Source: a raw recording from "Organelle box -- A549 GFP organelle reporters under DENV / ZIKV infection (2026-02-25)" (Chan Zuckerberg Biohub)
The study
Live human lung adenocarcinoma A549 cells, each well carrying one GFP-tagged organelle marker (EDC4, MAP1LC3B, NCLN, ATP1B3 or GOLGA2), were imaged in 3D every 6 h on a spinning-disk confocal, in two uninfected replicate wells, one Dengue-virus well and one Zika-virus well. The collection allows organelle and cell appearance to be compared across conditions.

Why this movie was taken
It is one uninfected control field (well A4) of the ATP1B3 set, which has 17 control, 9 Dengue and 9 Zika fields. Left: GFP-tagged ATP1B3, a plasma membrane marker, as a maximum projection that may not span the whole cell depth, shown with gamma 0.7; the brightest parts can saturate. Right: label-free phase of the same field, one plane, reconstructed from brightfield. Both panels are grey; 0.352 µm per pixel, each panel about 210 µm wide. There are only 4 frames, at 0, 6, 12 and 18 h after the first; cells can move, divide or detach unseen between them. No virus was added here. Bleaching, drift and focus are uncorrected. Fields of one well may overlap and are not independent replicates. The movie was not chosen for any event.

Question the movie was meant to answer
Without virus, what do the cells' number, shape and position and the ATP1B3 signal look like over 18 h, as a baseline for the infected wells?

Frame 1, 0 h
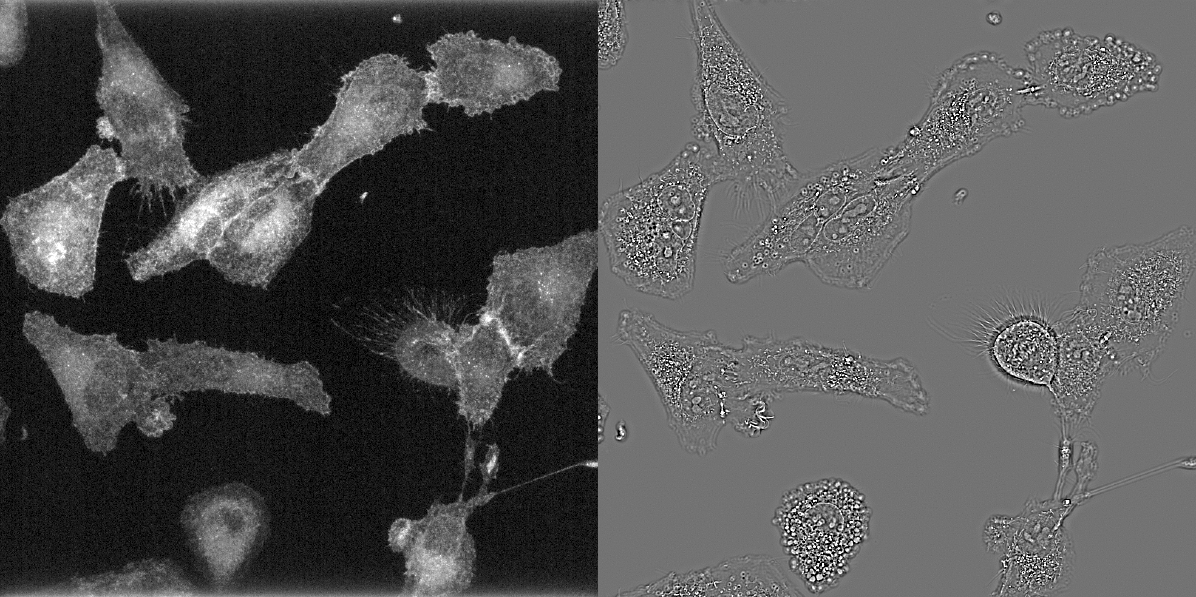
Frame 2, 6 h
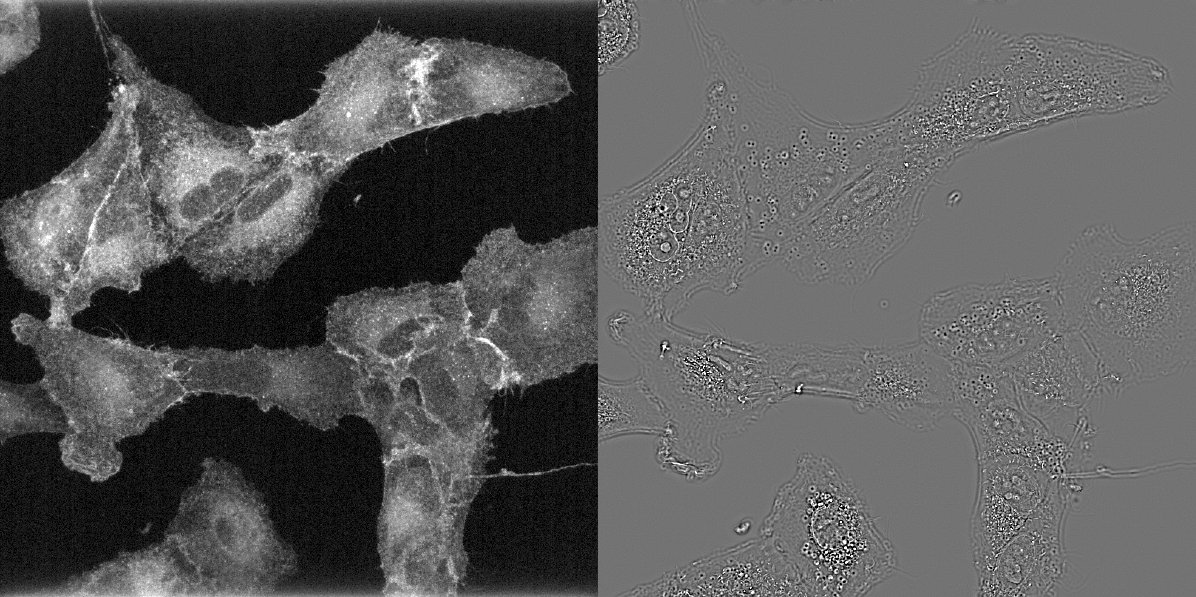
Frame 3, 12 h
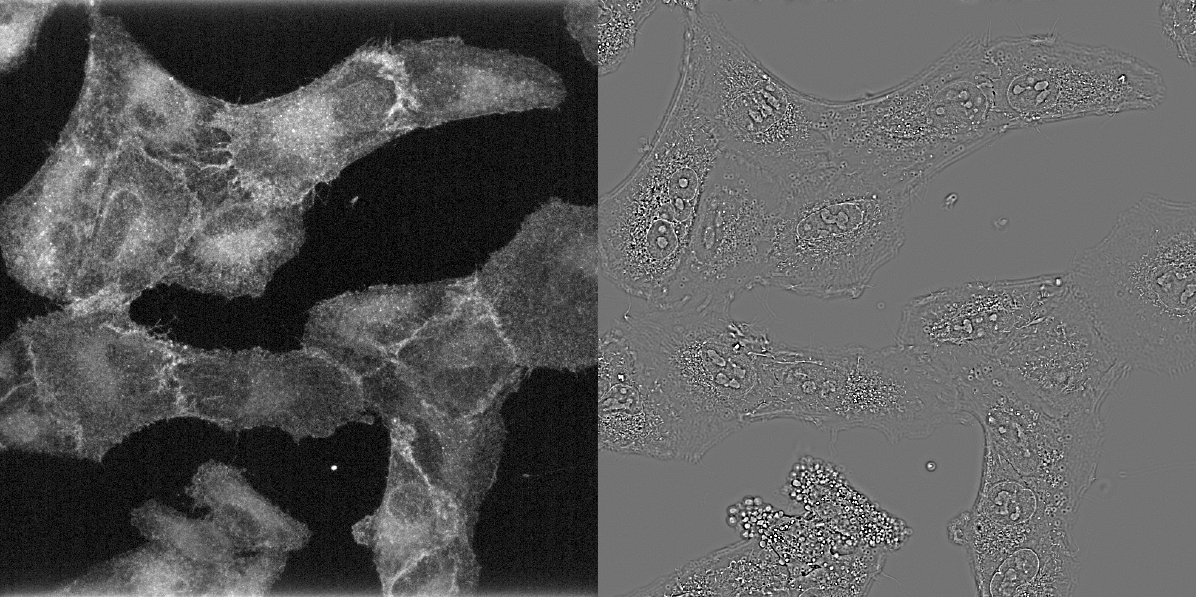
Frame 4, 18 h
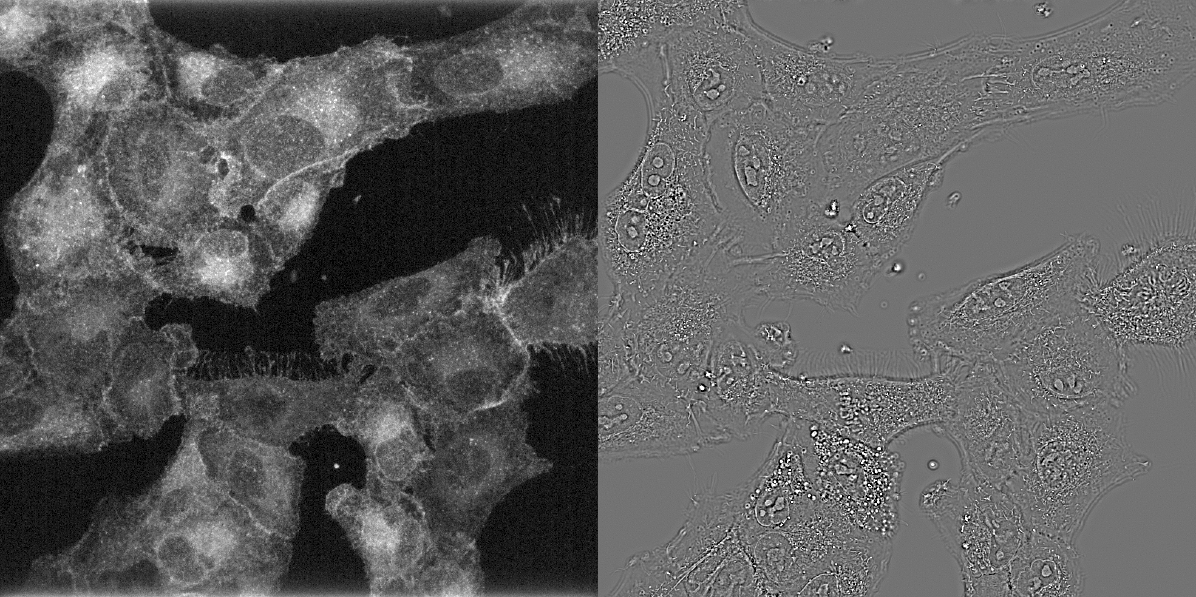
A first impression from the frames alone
A parked cell edge becomes a dense, parallel comb of ATP1B3 fibres whose tips end near the old edge. Seen: the bridging cell's upper edge lies in nearly the same place at 6 and 12 h. At 18 h it has drawn in by roughly 10 µm, leaving many parallel, closely spaced fibres along some 45 µm (by eye) with tips near the former edge. Established: retraction fibres stay anchored at old adhesions. Inference: a stable row of adhesions formed while the edge was parked and then held membrane, with the pump subunit in it, as the edge retracted. Tip position favours retraction over new protrusion.

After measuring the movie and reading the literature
Retreating cell edge leaves ordinary retraction fibres
When a cell's edge drew in by about 10 micrometres between two pictures, it left a row of thin membrane threads reaching back to about where the edge had been six hours earlier, and a neighbour whose edge had been advancing did much the same, as retreating or rounding cells are known to do.

Nothing here labels adhesions and nothing was filmed between 12 and 18 h, so anchoring and fibre formation are inferred, not seen. What is seen is one cell, in one field, whose upper edge drew in and left a dense row of thin threads.

The observation stands. After correcting about 1 µm of drift, the edge is in nearly the same place at 6 and 12 h (-0.7 ± 2.2 µm). At 18 h the body lies 10.6 µm further in (8.8-12.3), and the threads reach back to within 0.7 µm of the 12 h edge in GFP and 0.2 µm in phase. They are about 2 µm apart in phase, wider in noisier GFP. The maximum projection could merge threads at different heights, but cannot make them appear in the separate single-plane phase image too, and the gap was empty at 6 and 12 h.

Retraction fibres are the best reading. The average tip position matches the 12 h edge at both upper edges measured, this cell's and its right-hand neighbour's. Matching of detailed outline is weaker than I first stated: this edge is too straight to test, and the neighbour gives r = 0.76-0.80 in GFP but only 0.29 in phase. In the one other movie overlaid, the fibres did not follow the edge seen six hours before, which an unseen move could explain. This cell's lower edge pulled in slightly without a visible comb.

The 'parked edge' idea is not supported as a requirement. The neighbour's edge had advanced 11.6 µm between 6 and 12 h and still left a comb reaching its 12 h outline. That is one counterexample, and a pause shorter than six hours cannot be ruled out. Pump enrichment is not shown either: thread signal stays below the body mean.

The trigger is untested. The neighbour has curved strands over its nucleus, probably condensing chromatin, suggesting entry into division; the bridging cell cannot be judged.

Fibre fringes occur by eye in four of five other movies, three control and one Dengue; the Zika field had only stray fibres. These few fields support no virus comparison.

The record has no paper. The nearest work I opened, PMC10165398, reports that rounding HeLa cells leave fibres whose tips stay at the former footprint in mitosis; others describe their integrin anchoring and shape memory. What is left is that ATP1B3-GFP also marks such fibres in A549 cells, not found in two searches but expected of a surface protein. The finding is real and ordinary.

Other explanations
1. Outgrowth of filopodia from a stationary edge: for: not watched, 6 h gap. Against: the body edge moved in 10.6 µm and average tips lie at the old edge. Growth after retraction is not directly excluded. ~5%.
2. Trails left by a neighbouring cell: against: fibres join the new edge and stand perpendicular to it. ~1-2%.
3. Artefact (ripple, row noise, drift, projection): against: seen in two channels, gap empty at 6/12 h, drift ~1 µm. <1%.
4. Parking needed to build the anchors: for: this edge was in the same place at 6 and 12 h. Against: one advancing neighbour left a comb too. ~10% that parking is required; an effect on fibre density is untested.
5. Mitotic rounding versus interphase contraction as trigger: open for this cell; probable mitosis for the neighbour.

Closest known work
Nearest: PMC10165398 (opened, passages): HeLa cells leave retraction fibres as they round; in mitosis tips remain in place at the interphase footprint, in enzymatic detachment they slip. Same: tips compared with the former footprint. Differs: cell line, trigger known, molecular markers. Left as new: only that ATP1B3-GFP also marks such fibres in A549 cells, which is expected of a surface protein.
PMC4910015 (opened, passages): edge retraction in mitotic rounding, RhoA-dependent, active β1 integrin domains at the proximal end of fibres. Differs: molecular readouts.
PMC10920918 (opened, passages): retraction fibres are membrane tubes anchored by integrins, αVβ5, lacking canonical focal adhesion machinery; footprints give spatial memory. Differs: adhesion proteins imaged.
PMC7614879 (opened, passages): mitotic retraction fibres keep a memory of interphase shape.
PMC9106588 (abstract only): focal adhesion loss and mitotic retraction fibre formation.
PMC10397319 (abstract only): integrins and migrasomes on retraction fibres.
No paper showing ATP1B3 in retraction fibres was found in two searches.

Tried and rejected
Whole-frame phase correlation: implausible shifts of 15-26 px because cells move; static debris used instead.
Low-threshold 18 h body edge climbed onto fibres (6-9 µm); higher threshold gives 10.6 µm. 
Ridge tips: two of 16 at ~10 µm inside, checked against onset profiles.
Contour test: uninformative on the straight bridging edge; on the neighbour GFP 0.76-0.80 but phase 0.29, not claimed.
Neighbour's lower edge: body ~7 µm inside the 12 h edge with fibres; GFP limits 1 px outside to 13 px inside among columns 546-586 (2 px outside at most), phase limits scattered up to 20 px outside; counted neither way.
Same test in uninfected2_5: fibres do not follow the 6 h edge.
Bridging cell's lower edge: small pull-in, no comb.
Condensed chromatin in the bridging cell: not visible.

